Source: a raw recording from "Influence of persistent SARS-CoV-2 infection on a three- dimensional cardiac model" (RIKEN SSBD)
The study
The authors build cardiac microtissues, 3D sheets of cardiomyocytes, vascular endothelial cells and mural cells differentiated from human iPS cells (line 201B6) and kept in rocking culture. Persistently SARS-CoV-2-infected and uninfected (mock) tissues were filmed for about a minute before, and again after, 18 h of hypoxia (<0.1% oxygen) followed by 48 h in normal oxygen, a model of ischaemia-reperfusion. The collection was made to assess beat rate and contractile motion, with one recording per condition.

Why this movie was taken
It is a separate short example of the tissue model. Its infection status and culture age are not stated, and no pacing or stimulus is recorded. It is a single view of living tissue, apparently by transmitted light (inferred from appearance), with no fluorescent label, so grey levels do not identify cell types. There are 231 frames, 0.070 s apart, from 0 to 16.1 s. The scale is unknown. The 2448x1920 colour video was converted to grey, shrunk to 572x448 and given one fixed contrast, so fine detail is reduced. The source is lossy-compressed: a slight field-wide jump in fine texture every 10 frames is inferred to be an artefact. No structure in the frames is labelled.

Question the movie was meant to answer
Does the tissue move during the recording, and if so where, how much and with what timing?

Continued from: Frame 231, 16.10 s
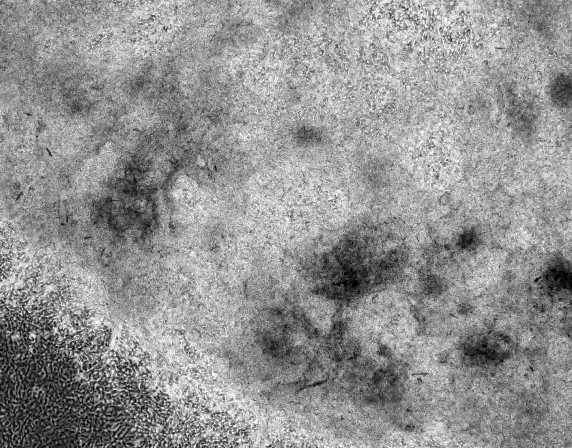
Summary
This cardiac microtissue contracts on its own. Some of its cardiomyocytes probably depolarise slowly to threshold and excite coupled neighbours. In heart muscle, calcium then shortens the sarcomeres, and its removal, with elastic recoil of matrix and vascular cells, restores the sheet.

Eight beats occur, beginning near 0.15, 2.2, 4.15, 6.15, 8.2, 10.6, 12.65 and 14.75 s, about 29 per minute. In each, the upper centre shortens first, losing about 2.4% of its area within 0.2 s, while the lower half is briefly stretched by about 0.4%. The lower half then shortens by about 0.7% as the upper centre releases. A beat takes about 0.6 s, followed by more than a second of rest.

The sixth beat came about 2.4 s after the fifth, roughly 0.4 s late, with unchanged size, order and duration. Later cycles returned to about 2.07 s. At 16.10 s the sheet resembles its starting form, showing no lasting deformation.

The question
The tissue moves repeatedly. Motion begins in the upper centre and spreads to the lower edge in about 0.15 s; tissue above and below is drawn toward mid-sheet. The far upper left moves little and the coarse corner zone stays still.

The movement is small: displacement reaches about 0.3–0.4% of the field's width. It is partly in the plane of the sheet, but landmarks also darken, sharpen or blur, so compaction or depth movement probably contributes. Absolute distance and depth displacement cannot be given without a scale.

Timing is good to about 0.1 s: cycles of 1.95–2.07 s, with one of 2.4 s, its rest lasting from about 9.0 to 10.6 s. Force, calcium and infection status are unknown.

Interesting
1. The upper centre leads every beat and releases first, while the lower half is stretched before it shortens. In ventricles with delayed activation, early-activated wall likewise shortens ahead of the rest (PMC10716988). The order is clear; whether slow conduction, a nearby pacemaker or stiffness sets it is not. Fast calcium or voltage mapping with timed pacing from different sides would test it.

2. The rhythm restarted after the late beat instead of returning to its old schedule. The same region led that beat, so slowed or reset pacemaking at the usual site is more likely than a new dominant site. I am sure of the delay, but unsure of its cause. Long recordings with optical mapping and timed pacing pulses would test it, comparing infected with mock tissue.

3. The corner zone does not move with the beat. It may be non-muscle, uncoupled or outside the sheet. Its stillness is clear, its identity is not. Troponin and connexin-43 staining with calcium imaging would distinguish these.

